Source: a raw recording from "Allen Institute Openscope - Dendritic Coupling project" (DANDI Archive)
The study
Awake, head-fixed mice, free to run on a wheel, watch a screen while two depths of a visual cortical area are imaged at once by dual-beam two-photon mesoscope. The project asks whether coupling between apical dendrites and cell bodies of pyramidal neurons depends on how well visual input matches predictions. Mice are habituated to image sequences and natural movies, whose patterns are violated in later sessions.

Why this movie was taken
It is one recording of many, not chosen for what it shows, with movies in their habitual forward direction. Female mouse 647715 (Rbp4-Cre;Camk2a-tTA;Ai93, 151 days), primary visual cortex; GCaMP6f in layer 5 pyramidal neurons brightens as calcium rises with activity. Left: nominal depth 16 µm, aimed at apical dendrites. Right: 319 µm, aimed at cell bodies. Bright cells can ghost at the same spot in the other panel. Movies: 'flower' 0.8–9.8 s, 'Touch of Evil' 10.8–19.8 s, 'worms' 20.8–29.8 s, 'Touch of Evil' 30.8–39.8 and 40.8–49.8 s; blank screen between. Recorded running is 0–1 cm/s. The 50.12 s excerpt has 160 frames, each averaging 3 raw frames (9.5 Hz), motion-corrected and denoised; contrast is fixed separately per panel. Scale not recorded.

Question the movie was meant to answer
Does fluorescence change in either plane, where and when, and is any change related between planes or to the movies?

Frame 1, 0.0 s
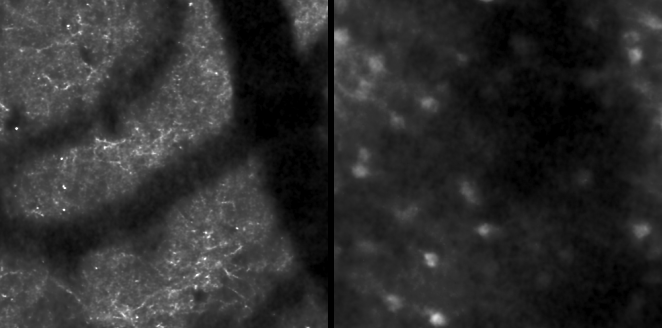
Layer 5 pyramidal neurons of primary visual cortex are filmed at two levels. Their cell bodies lie in the deep plane, and their apical trunks climb to the surface and branch into tufts. From other work, somata and basal dendrites receive much of the feedforward visual drive, while tufts in layer 1 collect feedback from other areas. Backpropagating spikes carry calcium up into the tuft, and dendritic calcium spikes can drive the soma to burst, so the two compartments can act together or apart. The familiar movies will test how their calcium signals relate when input is largely predictable.

Now, just before the first movie, the superficial plane holds a dense mesh of thin, beaded processes, probably mostly tuft branches, divided by broad unlabelled surface vessels. Deeper, some fifteen to twenty cell bodies stand out from diffuse neuropil; the close-up shows them unequally bright. The poorly lit deep region lies roughly below the widest vessel, so its blood probably blocks light there, and few visible cells need not mean few neurons.

One frame cannot separate calcium from GCaMP6f expression, so these bright cells and branches are a baseline, not evidence of firing. Nor can any tuft branch be assigned to a particular soma.

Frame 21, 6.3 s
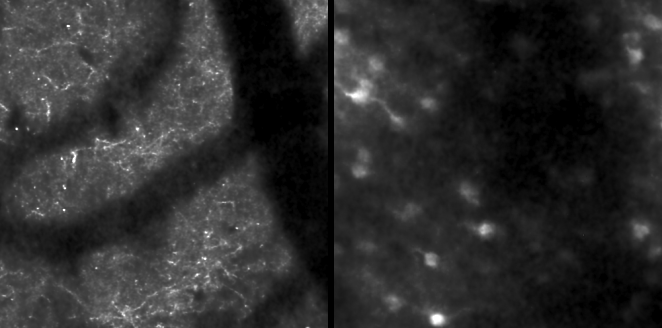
A few layer 5 neurons fire during the "flower" movie, most at their own times, while most somata stay near baseline. The first group comes about a second after movie onset: the soma at the lower edge of the deep plane jumps at 1.9 s, two right-edge cells flare between 1.9 and 2.5 s, and a lower-left soma follows at 2.5–2.8 s. The lower-edge soma stays near saturation for about a second and fades by about 4.4 s, so it probably fired a sustained burst. A cell at the left edge flares at 4.1 s, dims by 5.4 s and flares again at 6.3 s. This time the slender process beside it, with its far swelling, brightens more strongly, so calcium probably spread further into a dendrite, unless the swelling is a second active cell.

At 6.3 s a lower-central soma also brightens, and two short tuft segments light up that had stayed quiet at 4.1 s. They do not match the deep cells in position or shape, so ghosting is unlikely. The tuft could belong to the lower-central cell, or to the repeating cell with coupling only at its second flare, but no trunk links them and shared input would fit equally. One showing cannot tie any event to the movie's content.

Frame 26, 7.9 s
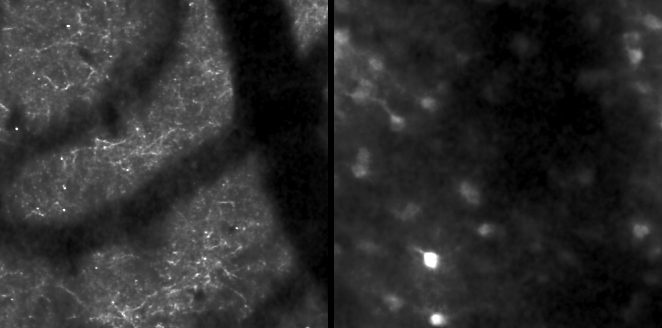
Layer 5 neurons keep firing one after another during "flower", and the swelling beside the left-edge cell now looks like a separate soma. It brightens sharply at 6.6 s and is still strong at 6.9 s, when the left-edge cell has already dimmed. Backpropagation takes only milliseconds, so a lag of about 0.3 s argues against my earlier suggestion of one spreading signal; the process between them is probably this second cell's own dendrite.

The lower-edge soma fires again, peaking around 6.6–6.9 s. The two tuft segments stay lit at 6.6 s, then fade largely by 6.9 s and almost fully by 7.3 s. The lower-central soma peaks at 6.6 s and falls over the same steps, as does the left-edge cell. The lower-central soma is the better candidate parent, since the left-edge cell's first flare came with no lit segment, but one match cannot establish that they belong together.

At 7.9 s a previously quiet soma flares abruptly, along with a short process, while no tuft brightens clearly. Its tuft may lie outside this thin plane or under a vessel, or calcium may not have reached it, so this is not proof of uncoupling.

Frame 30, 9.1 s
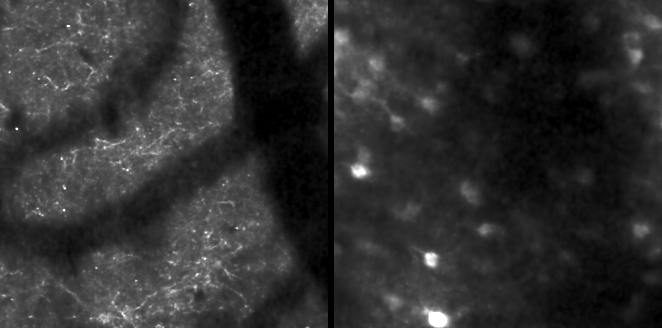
Layer 5 activity passes to other cells near the end of "flower", again without a shared burst. One member of a touching pair on the left of the deep plane fires between 8.2 and 8.5 s, peaks near 8.8 s and is already dimming at 9.1 s. Its partner barely changes, so the signal belongs to one neuron rather than to neuropil around both. The lower-edge soma, still bright from before, brightens again at 8.8 s and further at 9.1 s, probably because new spikes add calcium before the last load has cleared.

The soma that flared at 7.9 s stays near display saturation until about 8.5 s, then declines. Its process fades sooner, as expected if a thin dendrite clears calcium faster, although clipping could hide an earlier somatic fall.

Most of the tuft mesh holds steady. Only a spot at its lower border brightens, strongest at 9.1 s, and it lies directly over the lower-edge soma and rises with it, so it is probably that cell's ghost rather than a dendrite. These somatic events therefore have no clear counterpart in the tuft sampled here.

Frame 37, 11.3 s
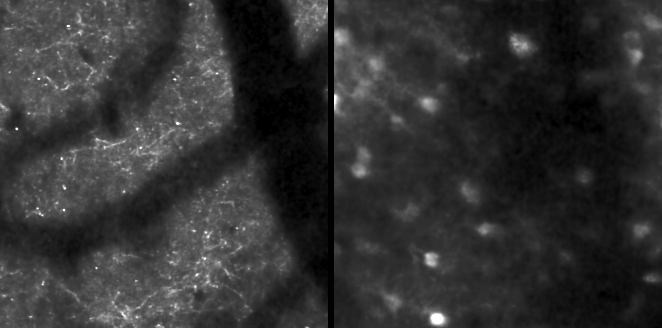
Layer 5 activity thins out across the blank, then resumes in different cells as "Touch of Evil" begins. Late in "flower", a soma among the upper-left cells flares by 9.5 s along with a process running away from it. The quiet member of the touching pair fires at 9.8 s, about 1.3 s after its neighbour, so the two neurons can be active independently. Both signals then decay, as does the lower-edge soma, with no strong new somatic event at 10.1 s.

A small right-edge cell brightens from 10.7 s, a faint soma beside the wide vessel climbs at 11.0 and 11.3 s, and a left-edge cell lights up at 11.3 s. The margin of the dim deep region thus does hold active neurons. This timing would fit a response to movie onset, but each frame averages about 0.3 s, and spontaneous firing remains possible.

A few isolated superficial points brighten at 11.0–11.3 s, perhaps spines or branches crossing the plane. No connected tuft segment does, so coupling to these somata is unproven.

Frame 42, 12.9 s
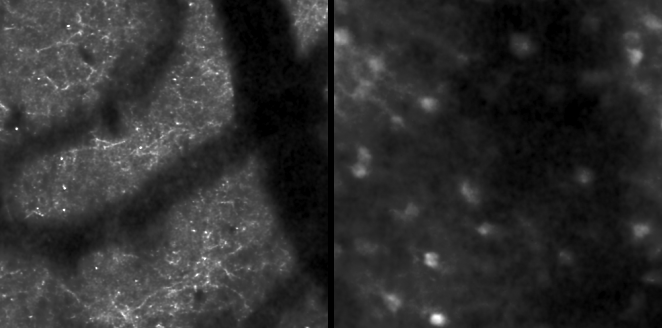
The brief burst of layer 5 activity after "Touch of Evil" begins is mostly decaying, and few new cells replace it. The soma near the wide vessel stays high through 11.7 s, drops by 12.0 s and is faint by 12.6 s, consistent with spiking stopping while calcium is cleared. A beaded structure beside it fades sooner and may be its dendrite or a small neighbouring cell. The left-edge cell also fades, and the upper-left corner soma rises modestly at 12.0–12.3 s. The lower-edge soma stays saturated longer, then begins to dim.

The lower-central soma brightens briefly at 11.7 s. It also brightened at 6.3 s, when two tuft segments lit up, but this time both segments stay quiet. That weakens a simple pairing, or means that this smaller event did not carry calcium into the sampled branches. In other V1 layer 5 neurons, about 40% of somatic events, mostly small ones, fade before reaching the tuft [PMC6974354].

In the tuft plane, several isolated points fade by 12.0 s, and no connected segment joins the somata. One movie onset cannot establish a visual response.

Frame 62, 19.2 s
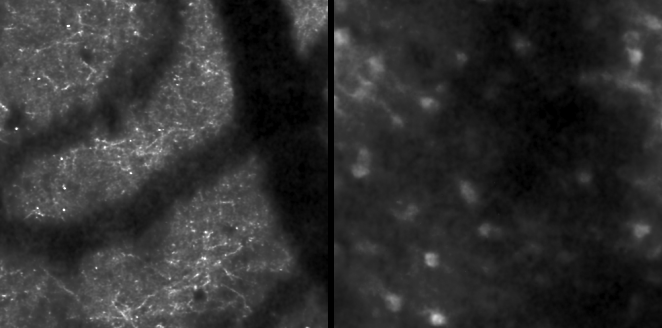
Several layer 5 neurons become active close together about 3 s into "Touch of Evil". By 13.9 s the upper-left corner soma saturates, and the soma beside the wide vessel, one farther down the right side and one near the lower left all brighten; a soma at lower right follows at 14.2–14.5 s. This is the nearest to a shared event so far, though the touching pair barely changes. Common visual input or a brief change in brain state could recruit them; the two later showings can test whether it is locked to the movie. Most have largely decayed by 15.1 s, while the corner cell falls more slowly from its larger signal.

The tuft joins in: a branched segment beside the lower vessel of the central strip lights at 14.2 s, peaks at 14.5 s and is gone by 14.8 s. Its peak falls with the lower-right soma rather than with the earlier cells, so that soma is the better candidate parent, although no trunk shows.

Deep activity then becomes sparse: cells at the left and right edges brighten at 16–17 s, and an elongated process near the right edge faintly at 19.2 s. Short tuft segments flare alone, one near the lower left at 17.7–18.0 s and one at the upper border at 19.2 s. Each is local and fades within a second, so it is calcium rather than a focus shift; the parent cells may lie outside the deep plane.

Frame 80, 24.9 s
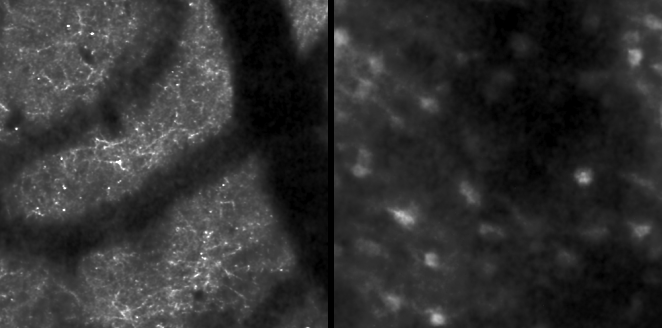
Layer 5 activity is sparse from the end of "Touch of Evil" into "worms", and its largest event begins in the tuft. The process near the right edge has faded by 20.2 s. An upper-left cell with a fine process starts to brighten at 19.5 s, peaks at 19.9 s and fades by 21.1 s; since it starts before the movie ends, it is not a response to the blank. No clear somatic burst follows the start of "worms".

At 22.4 s half a dozen segments of the lower tuft mesh flare together, and they are nearly back to baseline by 23.3 s. Somata show no comparable flare. Segments so close together and so synchronous probably belong to one tuft. In other V1 layer 5 neurons nearly all tuft events also appear in the soma [PMC6974354], so the parent cell probably lies outside the deep plane, though a local dendritic event is possible.

A small cell beside the touching pair is transiently bright at 24.0 s. A lower-left soma then flares at 24.6 s and a round soma right of centre at 24.9 s, when a short branched segment brightens in the central tuft strip. No bright deep cell lies at the matching spot, so it is not a simple ghost. It could be the tuft of either cell, but no trunk is visible, and shared input or chance would also fit one coincidence.

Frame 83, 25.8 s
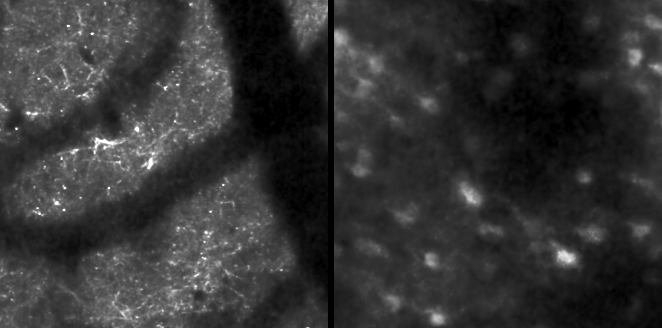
Layer 5 activity passes to new neurons about 5 s into "worms", now with the clearest overlap between planes so far. The lower-left soma has dimmed by 25.2 s, but the round soma and the branched tuft segment stay bright then and fade together by 25.5 s. That timing fits the round cell better as a possible parent of this branch, although the same cell was active at 13.9–14.2 s with this branch quiet.

A central soma and another at its lower right then brighten from 25.5 s to 25.8 s, the second more steeply and with a short process, probably its dendrite. Over the same steps, the segment near the central strip's lower vessel lights up. This is the segment that peaked with the same lower-right soma at 14.5 s, and soma and segment again rise and peak in step, which makes them the best-supported pair so far. Backpropagating spikes could link them, though shared input could too.

A branch at the upper border of the strip and several short segments in the upper-left tissue and the strip brighten as well, so tuft activity is spreading well beyond one neuron. None of the main segments lies over an active soma, so simple ghosting is unlikely. This single "worms" showing cannot establish a movie response.

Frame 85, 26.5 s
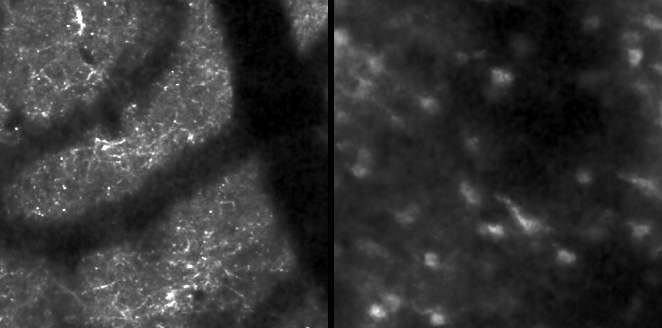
The tuft plane reaches its broadest activity so far midway through "worms". By 26.2–26.5 s segments are lit in the upper-left tissue, the central strip and the lower mesh at once, over about three times the area of the 22.4 s event, while the deep plane is no busier than at several earlier moments. Stable bright points keep their intensity, which argues against a focus jump. Input arriving across layer 1, or bursts in many cells that lie outside the deep plane, could produce this.

In the deep plane, the central soma drops sharply by 26.2 s while its lower-right neighbour fades more gradually. Between them, a slanted process brightens by 26.2 s and the cell body at its base by 26.5 s. This is probably one neuron and its dendrite: calcium rises readily in a thin process, so its earlier brightening does not prove that the dendrite fired first. A small cell beside it also rises, and by 26.5 s an upper soma and one near the lower-left edge flare.

The segment near the lower vessel fades along with the lower-right soma. The upper-border branch outlasts the central soma's sharp fall, weakening that possible pairing. A long upper-left segment and a patch in the lower mesh peak at 26.5 s, with no bright deep cell at either matching spot. With several cells active at once, timing cannot identify their parents or separate coupling from shared input.

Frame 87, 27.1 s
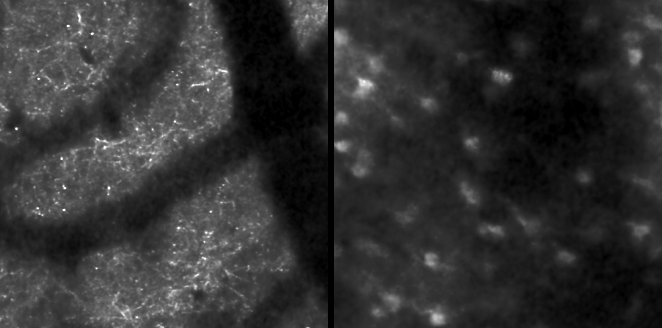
Layer 5 activity keeps turning over during "worms", and the broad tuft event subsides. The slanted neuron quiets: its thin outer process dims by 26.8 s while the base stays brighter, and both are faint by 27.1 s. That order supports one neuron whose thin dendrite clears calcium faster than its body. The lower-left soma also declines. In their place, an upper-left soma flares at 26.8 s, the upper soma right of centre peaks, and a central soma rises more modestly. These stay bright at 27.1 s, when a left-edge cell joins them.

Most tuft segments fade together between 26.5 and 27.1 s: the lower-mesh patch falls steadily, and the upper-left segment holds at 26.8 s and dims afterward. Short branches beside the wide vessel do the opposite, brightening at 26.8 s and strengthening at 27.1 s. They match the three somata in timing and overlie dark deep tissue, so they are not simple ghosts. Any of these cells could be the parent, but shared input or unseen neurons remain equally possible.

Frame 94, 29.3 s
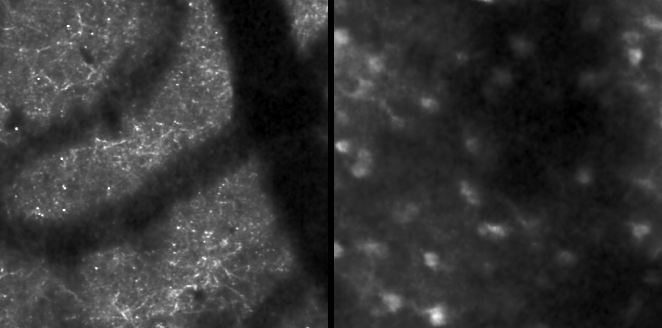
Layer 5 activity falls into a lull late in "worms", then several neurons start up together just before the movie ends. The upper-left soma and the upper soma right of centre drop sharply by 27.4 s. The central soma holds until 27.7 s and has faded by 28.4 s. The vessel-side tuft branches also fade by 27.4 s, so their timing fits the upper-left or the upper cell better than the central one.

The lower-edge soma flares strongly by 27.7 s and then declines slowly, still well above its starting level at 29.3 s, without a clear tuft counterpart. At 29.3 s the left-edge cell rises again, a lower-central soma brightens, and cells at the upper and left borders light up. In the same step several short tuft segments begin to brighten, mainly in the lower mesh, so both planes start up together.

A fine deep process near the upper-left cells also becomes slightly brighter between 28.4 and 29.3 s. Such a small, gradual change could reflect a focus shift as easily as calcium.

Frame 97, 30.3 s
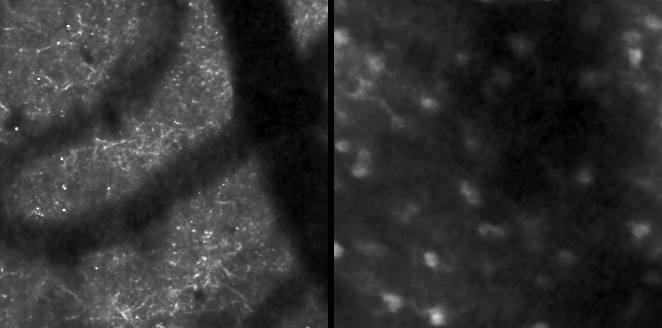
The layer 5 neurons that started up together late in "worms" peak at about 29.6 s and are quiet or fading in the blank. Both left-edge cells and two lower-left somata brighten sharply, along with the diffuse neuropil between the lower cells, probably from their own or neighbouring processes. This rise precedes the movie's end at 29.8 s, so it is not a response to its disappearance.

By 29.9 s the upper member of the lower-left pair and the elongated lower-central soma have dropped steeply, while the lower edge cell fades later, so spiking probably stopped at different times. The touching pair barely changes.

In the tuft plane, the segment in the lower mesh that began to brighten at 29.3 s is strongest at 29.6 s and has dimmed by 29.9 s, in step with the somata. It does not overlie a bright deep cell, which argues against ghosting, but with several somata active together, shared input explains the overlap as well as coupling.

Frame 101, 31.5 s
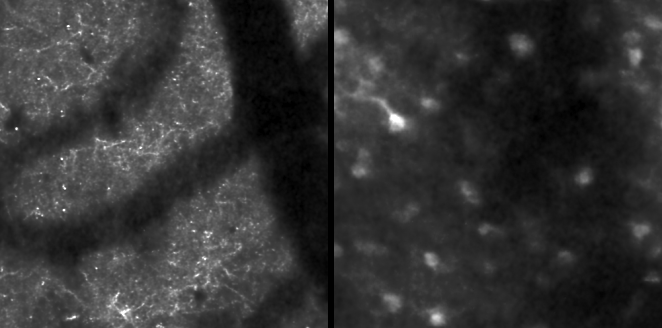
Layer 5 activity shifts to new neurons as "Touch of Evil" restarts at 30.8 s, while the left-edge cells from the previous burst fade. An upper-left neuron fires strongly: its process and soma brighten together by 31.2 s, and the soma saturates at 31.5 s. Because they are continuous and rise in step, the process is very probably its dendrite. This is the cell that flared beside the left-edge neuron at 6.6 s. The process that became slightly brighter before 29.3 s may be this dendrite.

By 31.5 s the soma beside the wide vessel rises modestly, and a soma on the right side starts to climb. The vessel-side soma also rose about half a second after the first onset, at roughly twice this size, so this could be a repeated response, but two showings amid constant firing remain weak evidence. The right-side soma did not respond to the first onset.

In the tuft plane, a branched segment and a short separate one near the lower border flare at 31.5 s, away from the newly active somata. They could be distant branches of these cells, or driven by shared input.

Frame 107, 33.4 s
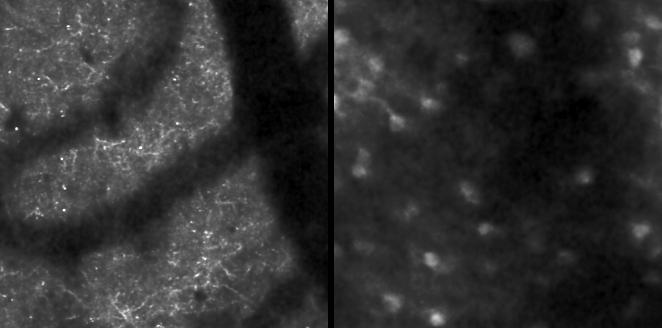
The layer 5 neurons that fired as "Touch of Evil" restarted fall quiet one by one. The upper-left neuron stays bright through 31.8 s, drops sharply by 32.2 s, then decays slowly, as expected once a spike burst ends. Its thin dendrite falls earlier. At 33.4 s the soma is still about twice its level before the movie and the dendrite is slightly raised, so calcium has probably not fully cleared. The soma beside the wide vessel holds through 31.8 s and declines from 32.2 s, a pace close to that after the first onset. The right-side soma peaks later, at 31.8 s, and drops by 32.5 s.

In the tuft plane, the branched lower-border segment has largely faded by 31.8 s, while the short one is still bright then and gone by 32.2 s. The short segment's longer course thus resembles the upper-left neuron, which also outlasts 31.8 s, but shared input fits equally. The two segments' different courses suggest separate neurons. At 33.4 s a left-edge cell brightens without a matching change in the tuft plane.

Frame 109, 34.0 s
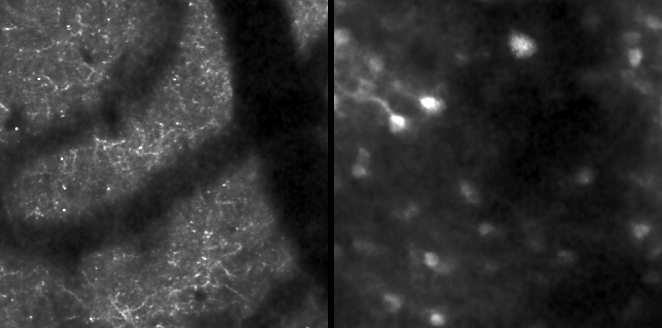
About 3 s into this second "Touch of Evil", three layer 5 neurons start firing almost together while most others stay near baseline. The round upper soma beside the wide vessel, the upper-left neuron and its neighbour have all jumped by 33.7 s, each about halfway up, and are brighter still at 34.0 s, when the last two reach saturation. A frame lasts about 0.3 s, so their order cannot be resolved and a common input could have recruited all three. The upper-left cell's dendrite brightens with its soma, so calcium rises through both, and a faint process also appears from the neighbour.

The first showing had its cluster of active cells at this same phase, and the vessel-side cell recurs, at 3.4 s and now 3.2 s after onset. The upper-left corner, right-side and lower-left cells do not, so any movie-locked response is partial, and chance remains possible.

No tuft branch clearly brightens with these strong somatic signals; their tufts may lie outside the sampled plane. The left-edge cell declines slightly by 34.0 s.

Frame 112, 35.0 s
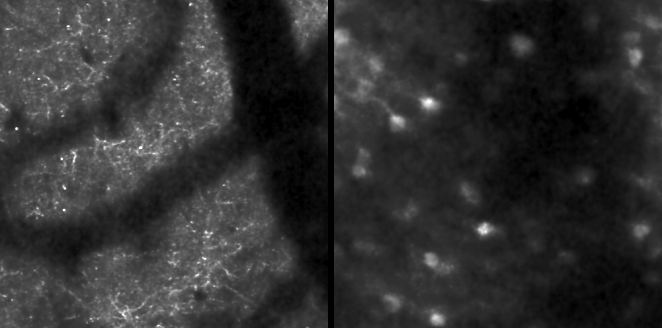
Layer 5 firing passes to other neurons about 3.5 s into this "Touch of Evil". The round upper soma and the upper-left neuron decline steadily from 34.4 s, with the latter's dendrite dimming too, so their spiking has probably slowed. The neighbour stays near saturation until 34.7 s, so clipping hides when its fall began. A lower-central soma rises at 34.4 s, peaks at 34.7 s and is lower by 35.0 s. One of two adjoining somata to its lower left brightens more modestly at 34.4 s, then fades.

In the tuft plane, a short segment in the left of the central strip follows the lower-central soma closely: lit at 34.4 s, strongest at 34.7 s, weaker at 35.0 s. It lies over dark deep tissue, so ghosting is unlikely. The same soma and segment also brightened together at 6.3–6.6 s, which supports a link, but the soma's weaker flare at 11.7 s left the segment quiet. A branch that joins only the stronger somatic events would fit both. Small segments nearer the wide vessel flare at 34.4 s and fade sooner, in step with the modest adjoining soma, suggesting that separate branches, perhaps of different neurons, are active.

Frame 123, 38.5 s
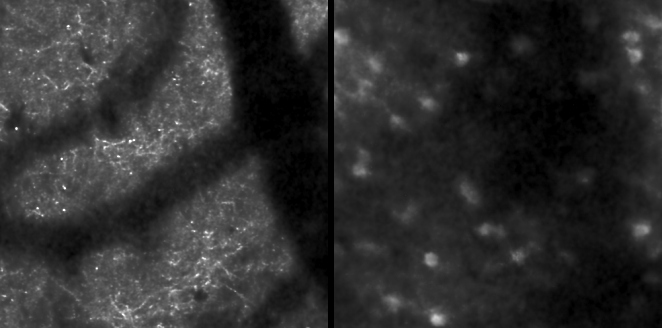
Layer 5 activity drops into a lull of about two seconds midway through this "Touch of Evil", then restarts in different neurons. The lower-central soma and the upper-left neuron's neighbour are much dimmer by 35.6 s and near baseline by 36.3 s, so their spiking has probably stopped. The left-strip tuft segment is also largely gone by 35.6 s. It has now risen and fallen with the lower-central soma in two separate events, which strengthens that pairing without excluding shared input or explaining why the flare at 11.7 s left it quiet. During the lull, only a left-edge cell clearly brightens, at 36.3 s, and it is faint by 37.2 s. The first showing also grew sparse after its cluster about 3 s in, but low activity is too common here to prove locking to the movie.

By 37.8 s an upper right-edge pair flares, especially its upper member, and is fading at 38.5 s, when an upper-central soma and one lower right of centre brighten. Beaded points along the upper border of the central tuft strip brighten from 37.8 s, perhaps small branches or spines, but they cannot be assigned to either group of somata.

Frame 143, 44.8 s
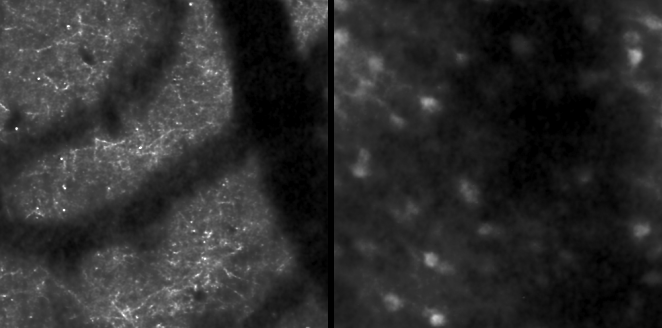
One right-edge layer 5 neuron dominates as "Touch of Evil" starts a third time, while the cells active at 38.5 s quiet by 39.4 s. In the blank, the lower-central soma fires at 40.0–40.3 s with its candidate tuft segment quiet, as at 11.7 s; both silent cases are its weaker events. The lower member of the right-edge pair has flared to saturation by 40.7 s, around movie onset, so a visual trigger is doubtful. It stays near saturation to 41.6 s, then dims slowly, probably because spiking continued or the calcium load was large. Its partner keeps a dim ring, as expected when GCaMP6f is excluded from the nucleus, so the two were active separately.

At 42.6 s a soma on the right of the upper-left group flares, and a short process appears beside the soma that fired at 7.9 s. The upper-left soma has dimmed by 43.8 s. Neither the vessel-side onset signal nor the cluster about 3 s in returns, which weakens the case for movie locking.

In the tuft plane, no segment follows the right-edge cell. At 43.2–43.5 s several segments of the lower mesh flare together and are nearly gone by 43.8 s, with no matching somatic rise. They largely repeat the group lit at 22.4 s, so this is probably one tuft whose cell body is outside the deep plane.

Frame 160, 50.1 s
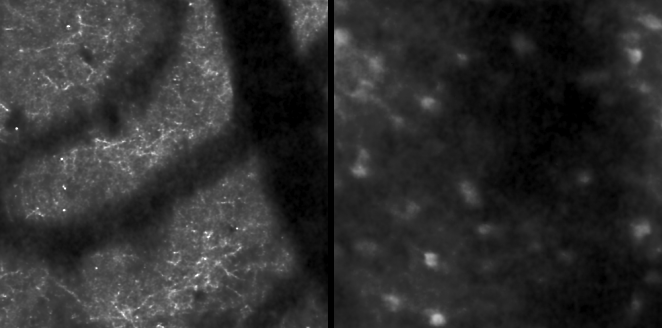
Layer 5 neurons keep firing one by one through the rest of this "Touch of Evil", then fall quiet as it ends. A cell at the upper-left border flares strongly at 45.1–45.4 s. A lower right-edge soma flares at 45.7 s, is much dimmer at 46.7 s and is near baseline by 47.3 s, so its spiking was probably brief. The upper-left neuron brightens modestly at 46.0 s and another right-edge cell at 46.7 s. By 47.3 s that cell has dimmed, and an upper-right corner cell and a compact upper soma flare together, peaking at 47.6 s; both fade by 49.2 s. A right-side soma rises modestly at 48.2 s.

In the tuft plane, a few small lower-mesh segments brighten at 45.4–45.7 s, alongside the first right-edge soma. Another group in the lower mesh flares at 49.2–49.5 s, mostly different branches from those lit at 43.2 s, with no matching strong somatic flare. Tuft activity without a visible soma is thus recurrent here, as expected when many parent cells lie outside the deep plane.

At 50.1 s, just into the blank, no clear offset response appears. Across the excerpt, both planes show local calcium events and some overlap in time, but the three showings do not establish movie locking, and no traced trunk proves coupling.

